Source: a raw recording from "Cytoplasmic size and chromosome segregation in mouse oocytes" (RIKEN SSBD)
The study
The authors make the cytoplasm of mouse oocytes smaller or larger, film controls alongside, and test whether cytoplasmic size affects the acentrosomal spindle and chromosome segregation in meiosis I.

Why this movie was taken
It is one of many raw recordings made to compare oocytes with halved, doubled or control cytoplasm. Which of these this oocyte is was not recorded; it was not chosen for what it shows and may be uneventful. Left panel: confocal fluorescence, a maximum projection of 11 planes 4 µm apart, so depth is lost. Green (EGFP) is probably spindle microtubules and magenta (mCherry) probably chromosomes; both are inferred. Right panel: transmitted light, middle plane only. 162 frames, about 5.17 min apart, 0 to 832 min; 0.119 µm per pixel, field 53 µm. The stage at the first frame is not recorded. 41 frames are missing and black. Jumps of the whole field are probably the microscope re-centring. Images are smoothed, gamma 0.8, with fixed contrast per channel; bleaching is uncorrected, and a weak channel can show mostly background.

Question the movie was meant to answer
How do the spindle and chromosomes behave over time in this oocyte, for comparison with oocytes of other cytoplasmic sizes?

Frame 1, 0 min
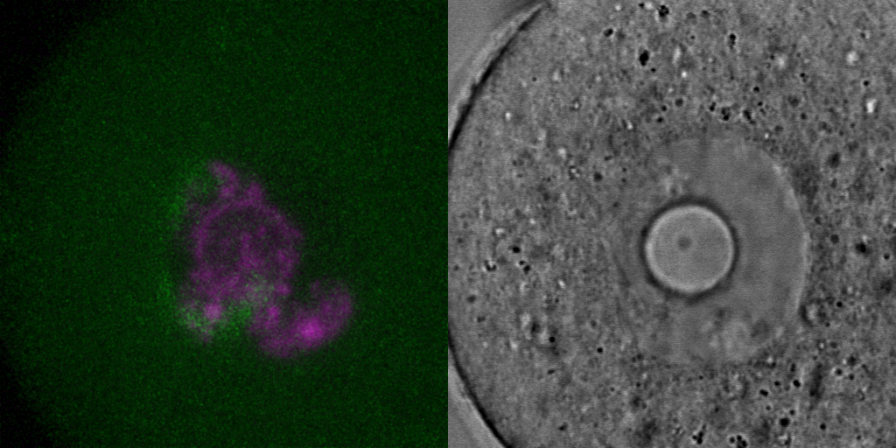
A fully grown mouse oocyte enters meiosis I by dissolving its large nucleus, the germinal vesicle, and condensing its paired homologous chromosomes (bivalents). It has no centrioles, so many microtubule-organising centres, together with chromatin-driven nucleation, build microtubules that sort into a bipolar spindle. In other work, bivalents align over several hours, the spindle moves to the cortex along actin, and one set of homologues is expelled into a small polar body. The experiment asks whether cytoplasmic volume, which may set spindle size and dilute nuclear factors that restrain errors, changes how faithfully this goes. This oocyte's size class is unknown.

Here the oocyte is still in late prophase I, at or close to germinal vesicle breakdown. The nucleus remains a clear, organelle-free area about 22 by 27 µm, holding an intact nucleolus of 10–11 µm. The probable chromatin marker rings the nucleolus and extends into clumps beyond it, the arrangement typical of transcriptionally silent, competent oocytes; separate bivalents are not resolved. The probable microtubule marker is mostly diffuse in the cytoplasm, but faint patches hug one side of the nucleus, probably early microtubules around organising centres. The nuclear border is sharp on the opposite side and indistinct there, which could mean breakdown is starting locally, or simply that the focal plane grazes the envelope. No spindle exists yet.

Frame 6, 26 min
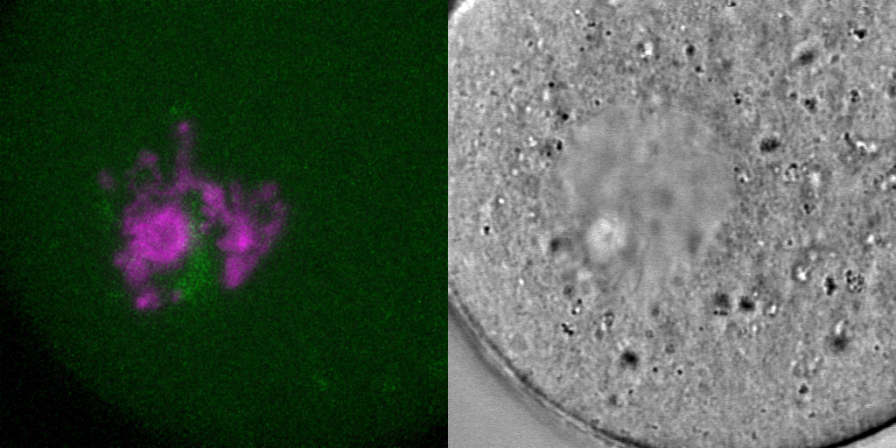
Germinal vesicle breakdown happens here, between 21 and 26 min. Through 21 min the nucleus keeps a traceable border, and the nucleolus stays near 10 µm. By 26 min that border has dissolved into a hazy, mottled zone still poor in organelles, so nuclear and cytoplasmic contents are probably only beginning to mix. The indistinct border at 0 min was therefore more likely an effect of focal plane than local breakdown.

The nucleolus is disassembling at the same time: its remnant is about 5 µm wide, and the surrounding chromatin ring has contracted too, so defocus alone does not explain the change. The chromatin marker is abruptly brighter and clumpier, consistent with condensation and collapse around the shrinking nucleolus. CDK1–cyclin B, known to drive these steps in oocytes, is the likely trigger.

The microtubule patch persisted beside the nucleus and now lies between two chromatin masses in projection. Microtubules may be gaining access to chromosomes, but no spindle has formed.

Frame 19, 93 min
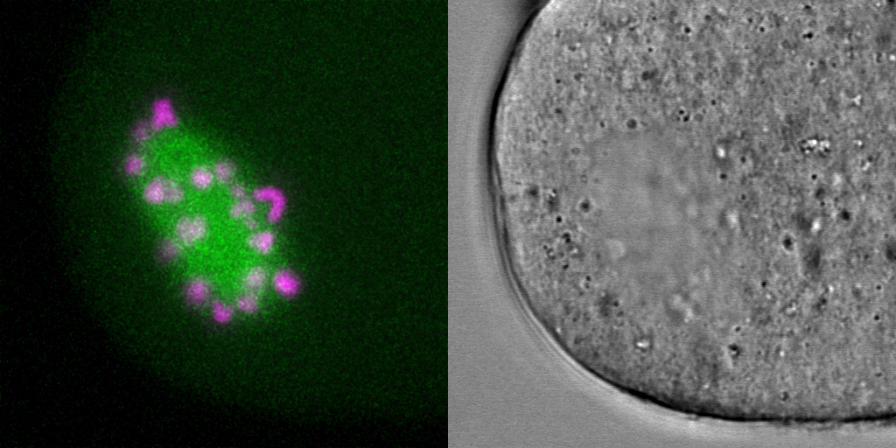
The oocyte has built an acentrosomal spindle and is now elongating it, while its chromosomes remain unaligned. By 36 min the chromatin has gathered into a clump about 14 µm across, with microtubules among and beside it. A shrunken ring, about 7 µm across and probably left from the nucleolar chromatin, can still be traced at 41 min and is lost by 52 min. Microtubules are still sparse at 47 min, but by 72 min they form a dense, slightly oval mass about 16–19 µm long. Chromatin-driven Ran-GTP nucleation and organising-centre activity probably combine to fuel this growth.

By 83 min the mass has stretched to about 23 µm, and it lengthens to 24–26 µm by 93 min with little change in width. Outward sliding of antiparallel microtubules by kinesin-5 is a likely cause. The axis is clear, but the ends are broad, so focused poles are not yet evident.

The clump has resolved into discrete bodies, probably bivalents, many at the spindle's edge and some near its ends. One is strongly bent, perhaps under microtubule force. This is prometaphase, with no metaphase plate.

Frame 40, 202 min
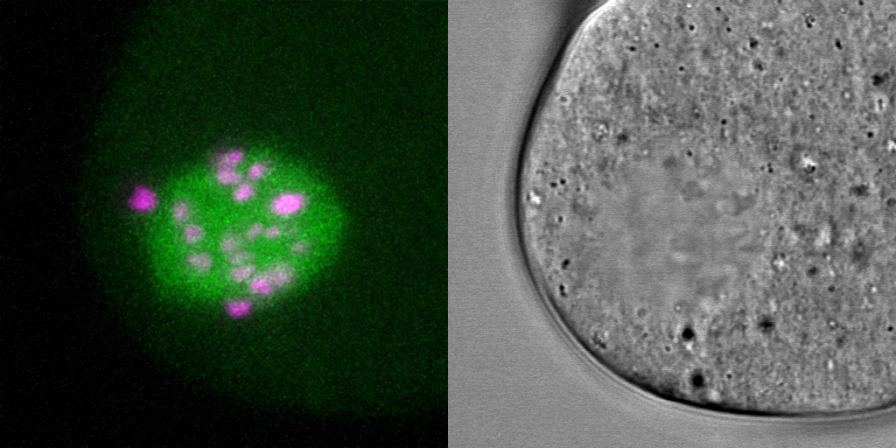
The oocyte has stopped lengthening its spindle and is instead making it wider, while its bivalents begin to gather between the ends. The microtubule mass is still about 24–25 µm long but has broadened from roughly 14 to 20 µm. Continued microtubule nucleation, not yet matched by pole focusing, probably explains this. The ends remain broad, so bipolarity is still immature. The long axis had turned by 129 min; rotation of the spindle or of the whole oocyte could account for that.

At 129–145 min, bivalents still occupy nearly the whole length, many along the surface. By 165 min several look stretched along the long axis, suggesting pulling from opposite sides. By 202 min most occupy a looser central band, consistent with partial congression by motors and kinetochore attachments. The strongly bent body is no longer recognisable after 129 min.

One chromatin body now lies just beyond the cortex-facing end, unaligned. The gap between spindle and nearest cortex narrows from about 9 µm at 119–129 min to 5–6 µm at 202 min, partly because the spindle widens, but its centre has also come some 2 µm closer since 171 min. This could be the first sign of migration or passive drift. This is still prometaphase.

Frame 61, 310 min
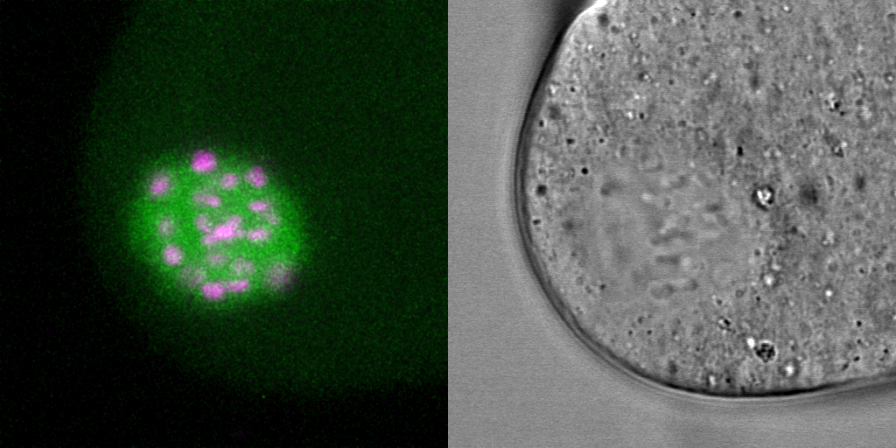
The oocyte has recaptured its stray chromosome but is still struggling to sort bivalents into a plate, almost five hours after germinal vesicle breakdown. The outlying body returned to the spindle edge by 217 min, and by 238 min it had joined others lining the cortex-facing side, so congression was incomplete and reversible. By 274 min, more bivalents had gathered between the ends. Motors such as CENP-E and repeated correction of kinetochore attachments are probable drivers.

By 310 min, many central bivalents are roughly parallel rods along the apparent spindle axis, resolved in transmitted light too, suggesting opposing pulling forces. Several remain near the cortex-facing side and one at the opposite edge, so this is still prometaphase.

The spindle has become rounder, about 20 by 18 µm, with no focused poles. It may have shortened, or tilted in the projection. The spindle centre is perhaps 3–4 µm closer to the nearest cortex, but this could be passive drift rather than actin-driven migration.

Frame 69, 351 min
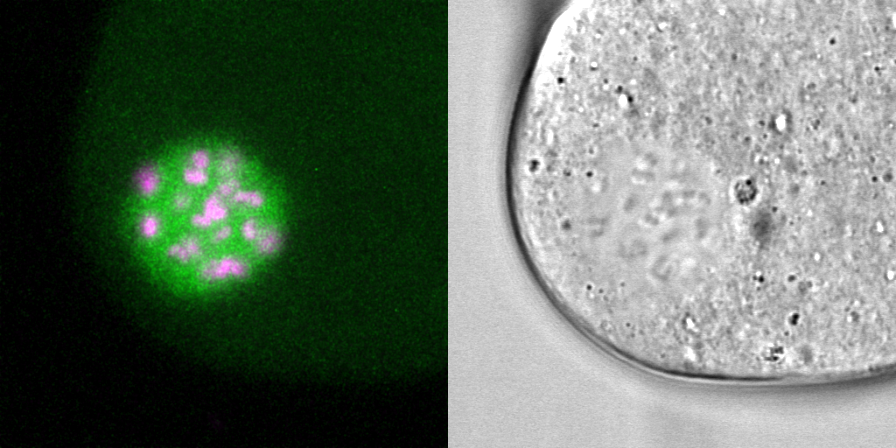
The spindle is turning within the oocyte while its bivalents stay dispersed, so this still reads as prometaphase, about 5.4 h after germinal vesicle breakdown. Two peripheral bivalents moved some 45° around the spindle's edge to reach or stay on the cortex-facing side, and the central rods swung from parallel to oblique by 331 min. Bivalents on the far side shifted less, so this is not a simple in-plane turn; tilting or individual chromosome movements probably contribute.

By 336 min most bivalents look like short, separate dots across a nearly circular microtubule mass about 19 µm wide. That could be an end-on view of bivalents spread over a broad equator, or a genuinely rounded spindle with poor alignment; with depth lost, the projection cannot decide, and absent poles are weak evidence for immaturity.

The spindle centre remains about 17 µm from the facing cortex, so the earlier approach has not continued and directed migration is not evident. No homologue separation is visible.

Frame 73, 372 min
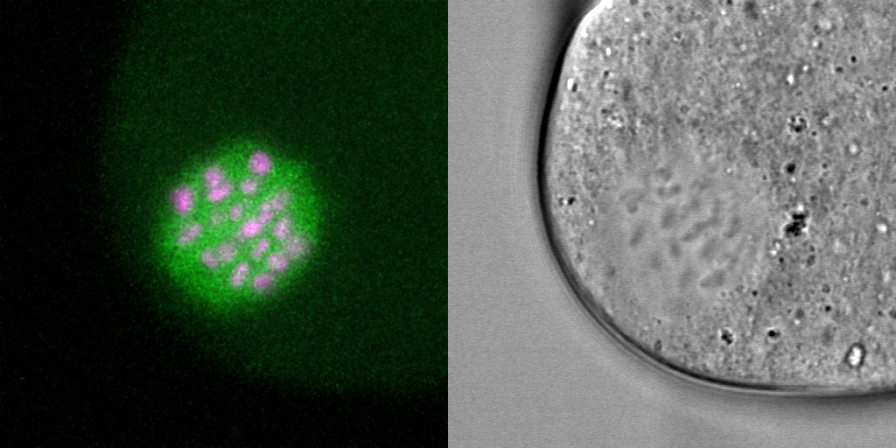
The bivalents are now turning to share a common orientation, which suggests that more of them are under opposing pull from the two spindle halves. At 351 min their long axes pointed in mixed directions and several overlapped. By 362 min many were oblique rods, though some still lay crosswise. By 372 min most elongated bodies lie nearly parallel, in transmitted light too. This makes a purely end-on view less likely now. About 19 bodies can be counted, close to the 20 bivalents expected in mouse, so homologue separation is not evident.

Kinetochore attachment, with Aurora B/C-dependent correction of errors, is the probable cause. Orientation is running ahead of alignment: bivalents form a broad band across the apparent axis, leaving a microtubule-rich crescent toward the cortex. Some still sit at the spindle edge, so this is late prometaphase at most, about 5.8 h after breakdown.

The spindle remains roughly round, 19–20 µm across, and its centre is still about 17 µm from the facing cortex, with no sign of migration.

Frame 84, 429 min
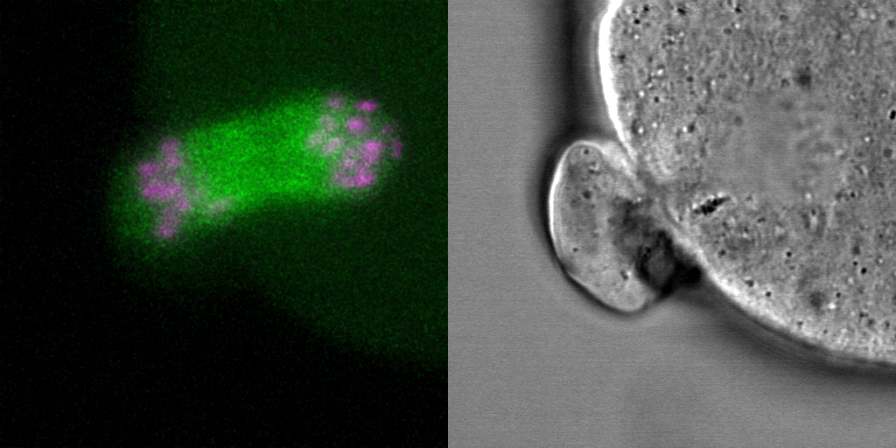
The oocyte has gone through anaphase I and is dividing asymmetrically, about 6.7 h after germinal vesicle breakdown. At 398 min it still held about 20 bivalents as roughly parallel bodies in a broad band, with the spindle centre about 14 µm from the nearest cortex. By 424 min homologues were separating: smaller bodies, roughly 30 of them resolvable, spread along most of a spindle that had lengthened from about 21 to 25 µm. Segregation therefore began between 398 and 424 min, probably when APC/C activated separase, which cleaves arm cohesin. The spindle had moved outward, its centre about 12 µm and its outer edge only 1–2 µm from the cortex, which did not yet bulge.

Five minutes later, at 429 min, two chromosome sets lie about 22–24 µm apart. The outer set is in a polar-body bud about 10 by 20 µm, while the inner set remains in an organelle-poor region of the oocyte. A midzone about 10–11 µm wide passes through the constricted neck, so cytokinesis is incomplete; the bud implies actomyosin contraction. In other mouse oocytes the membrane also protrudes only after anaphase onset, as CDK1 inactivation triggers actin that propels the spindle into the cortex [PMC6168559]; the same is probable here.

One faint elongated body trails at the spindle edge near the neck, probably a lagging chromosome whose fate is undecided.

No tight plate was seen beforehand; it may have formed in the missing frames (403–419 min) or been hidden by tilt.

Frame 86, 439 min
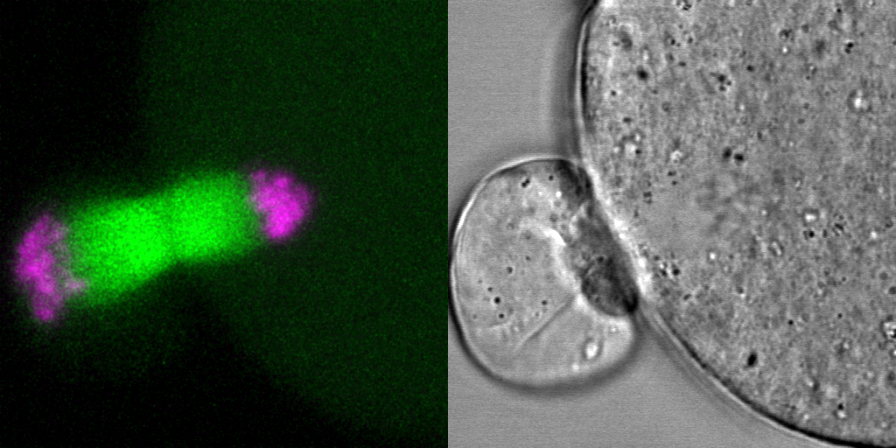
The oocyte is driving its homologue sets further apart while the division furrow tightens around the spindle midzone. The chromosome sets now lie about 29–30 µm apart, up from 24 µm, a separation of roughly 0.5 µm/min. Sliding of antiparallel microtubules, as in anaphase B, probably contributes.

The midzone has brightened and split into two dense halves around a thin marker-poor line at the neck, where the bundle has narrowed from about 11 to 8 µm. In other cells such a line marks the overlap zone, packed with proteins such as PRC1 and centralspindlin, so a midbody is probably forming. Microtubules still bridge the neck, so abscission is not evident.

The set kept by the oocyte has compacted into a clump about 8 µm across, while the polar-body set remains broad. The probable laggard now sits at the inner edge of the polar-body set, so it is likely joining it.

The polar body looks larger, about 18 by 27 µm, probably from cytoplasmic inflow, though a different focal plane could contribute.

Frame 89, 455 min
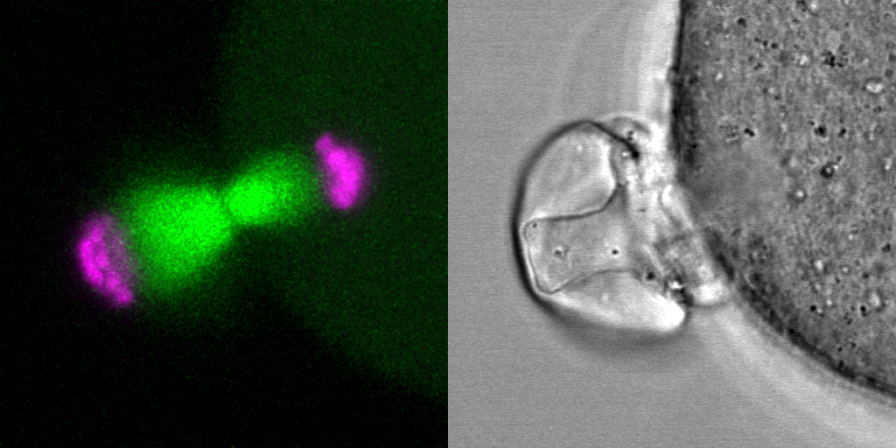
The oocyte has moved into telophase I: anaphase B sliding has essentially stopped while the division furrow keeps closing. The homologue sets remain about 30 µm apart, but the microtubule bundle at the neck narrows steadily from about 8 to roughly 4 µm. An actomyosin ring is probably squeezing midzone microtubules toward a midbody; the bridge persists, so abscission is not evident.

Both chromosome sets have compacted into plates crossing the spindle axis. The probable laggard merges with the polar-body set by 444 min, so no separate straggler is now resolved. The sets stay condensed, as expected in oocytes, which normally enter meiosis II without rebuilding nuclei.

The polar body does not enlarge further but becomes strongly lobed. By 455 min, two clear, organelle-poor lobes flank a central strip overlying its chromosomes and microtubules. They are probably blebs, where cytoplasmic pressure pushes out weakly anchored membrane, although folding of the polar body could look similar.

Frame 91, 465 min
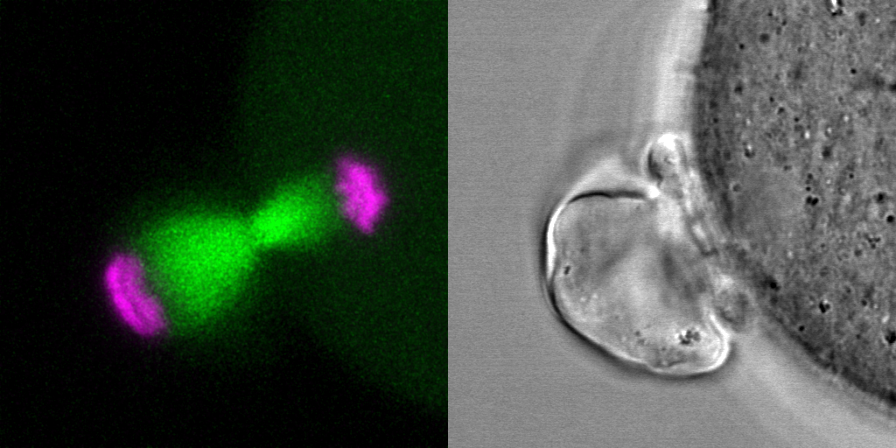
The oocyte is holding its homologue sets apart in telophase I while the polar body, still joined to it, reshapes its surface. The chromosome sets stay about 29–30 µm apart, confirming that anaphase B sliding has stopped. The microtubule bridge thins only slightly, to roughly 4 µm, and still crosses the neck with its thin marker-poor line. Furrow closure has therefore probably slowed as the ring meets the packed midzone, and abscission is not evident.

One clear lobe of the polar body is no longer seen at 465 min, and the other has shrunk to a pale, defocused crescent outside the dark edge of a granular body about 22 µm across. Blebs being pulled back by actomyosin rebuilt beneath the detached membrane would look like this, but so would persistent folds turning out of the single focal plane, and the movie does not separate the two.

The polar-body chromosomes pack into a smoother, gently curved plate, with no separate laggard resolved. Microtubules on that side fan out more diffusely and look dimmer, perhaps from early spindle disassembly, although bleaching could contribute.

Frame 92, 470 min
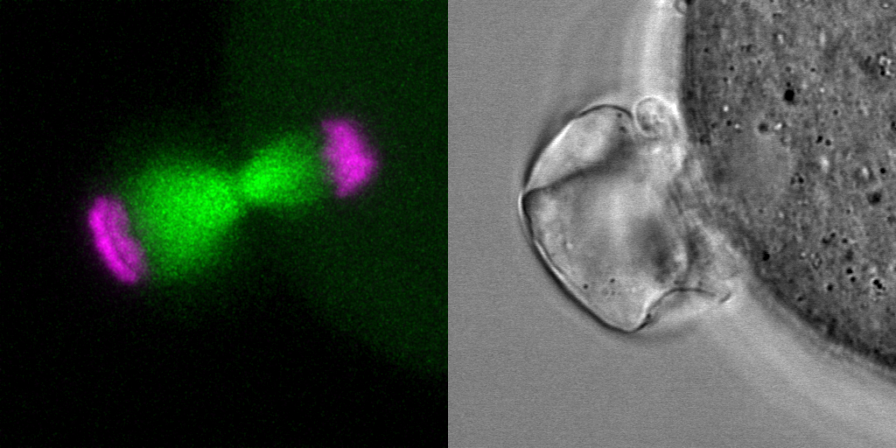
The oocyte remains in telophase I, with its polar body still tethered and its surface still changing. The pale crescent on the polar body's outer margin is again a broad, clear lobe in focus, divided from the granular cytoplasm by a distinct edge, and a smaller one bulges near the neck. Renewed blebbing is possible: pressure lifts weakly anchored membrane, and actomyosin later pulls it back.

The division axis has also swung about 5°, so the polar body is probably pivoting slightly on its bridge. Movement of persistent folds through the single focal plane could therefore make lobes appear to come and go as well.

The division machinery itself hardly changes. The homologue sets stay about 29–30 µm apart, both condensed and without a resolved laggard. Microtubules still cross a neck about 4 µm wide, so abscission is not evident. On the oocyte side they look slightly broader and less tightly bundled, perhaps loosening away from the midzone, but one interval cannot establish a trend.

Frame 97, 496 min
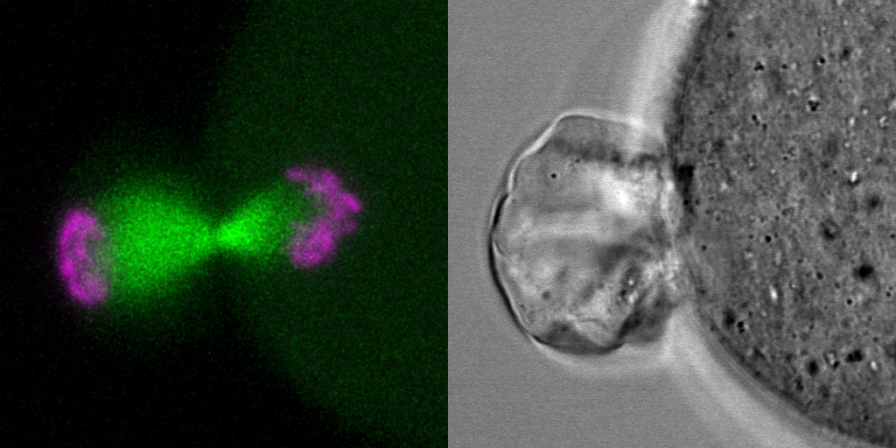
The oocyte is passing from telophase I toward meiosis II: its retained chromosomes are loosening from a compact plate while the old midzone still tethers the polar body. That set begins to open by 486 min, and by 496 min it is a ragged arc about 12 µm across, up from 9–10 µm, with separate clumps and its concave side facing the bridge. Falling pull from the meiosis I spindle, or early microtubule regrowth as CDK1 activity rises again, could cause this; no new spindle is recognisable. The polar-body set also thickens into a curved, partly hollow shape, though tilt may contribute.

The sets remain about 29–30 µm apart. Oocyte-side microtubules stay dense near the neck but thin out toward the chromosomes, supporting the suggested loosening away from the midzone. The bridge narrows to roughly 3 µm, so abscission is still not evident.

The division axis swings another 10° or so. The polar body's outline becomes rounder and sits closer against the oocyte, but clear lobes and folds still cross its interior at 496 min, so its cortex has not yet settled.

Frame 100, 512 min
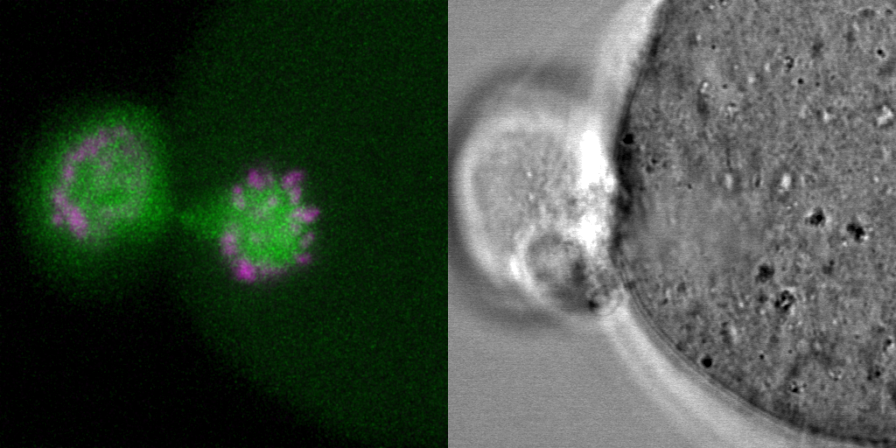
The oocyte is dismantling its meiosis I midzone and building a new microtubule mass among its retained chromosomes, probably the start of the meiosis II spindle. Microtubules fill the chromosome arc by 506 min; by 512 min they form a ball about 9 µm wide, ringed by separate chromosome clumps, while those at the neck fade to a faint tether. Rising CDK1 activity and chromatin-driven nucleation are likely causes. The ring could be a tilted view of this ball, and no bipolar axis is evident.

The homologue sets now lie only about 21 µm apart in projection, down from 30 µm. Loss of midzone support may let them recoil, but the polar body goes out of focus by 512 min, so tilting out of plane probably contributes. Abscission cannot be judged.

Polar-body chromosomes also spread into a dimmer arc around diffuse microtubules. The polar body itself is still deeply folded at 501 min and smooth by 506 min, so its cortex has probably settled.

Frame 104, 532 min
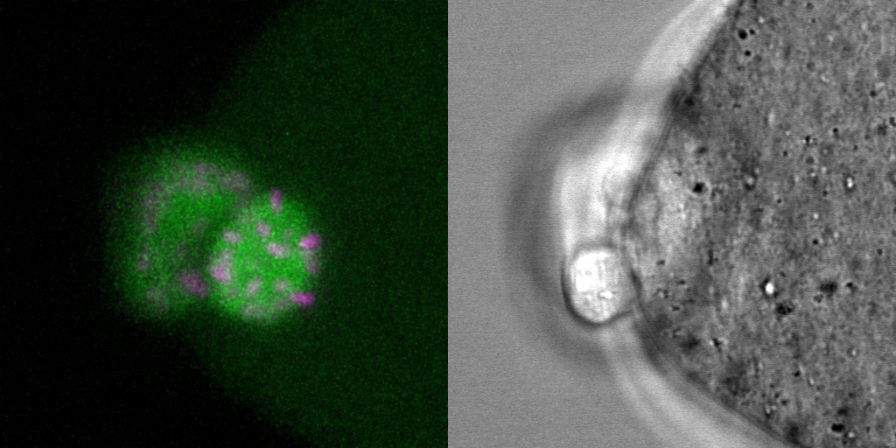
The oocyte is enlarging its new meiosis II microtubule mass while its chromosomes disperse around it, repeating the disordered ball stage that preceded its first spindle. The mass grows from about 10 µm to roughly 13 by 15 µm, probably through chromatin-driven and organising-centre nucleation under rising CDK1 activity. Separate chromosomes, probably dyads, now lie across its face as well as at its rim, so the earlier ring was probably part of a shell or an oblique view. With no clear axis or plate, this is early prometaphase II.

The microtubule tether is no longer resolved from 517 min, consistent with midzone disassembly, but abscission cannot be judged. The chromosome sets appear only about 9 µm apart because the polar body has probably swung out of plane and overlaps the oocyte, which favours tilt over true recoil. Its chromosomes spread into a faint, broad ring around diffuse microtubules, while a small round lobe or fragment beside it stays in focus.

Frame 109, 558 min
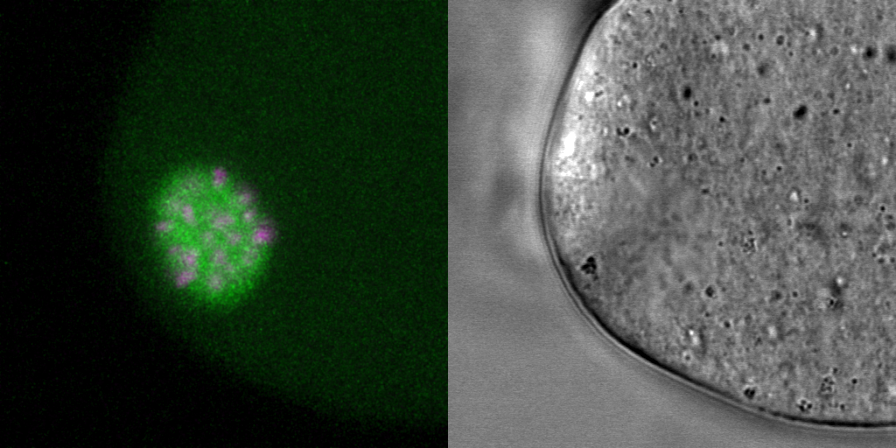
The oocyte is consolidating its meiosis II microtubule mass, which lengthens only slightly, from about 15–16 to 17 µm, while its width stays near 14 µm. Growth is slowing compared with the previous interval. Chromatin-driven nucleation may be approaching a balance with microtubule loss, and antiparallel sliding may be starting to stretch the ball. A different view of a slightly oval body could explain the small change.

The chromosomes, probably dyads, remain scattered across the mass and along its rim, with no plate or focused poles, so the oocyte is still in prometaphase II.

The polar body's chromatin and microtubules shrink to a faint patch by 543 min and are absent by 548 min, while its small lobe slips over the oocyte and out of view. The spindle meanwhile appears in transmitted light as an organelle-poor zone inside a newly sharp cortex. Rolling of the whole oocyte, or a shift in the imaged depth, is likelier than polar-body loss or resorption; abscission still cannot be judged.

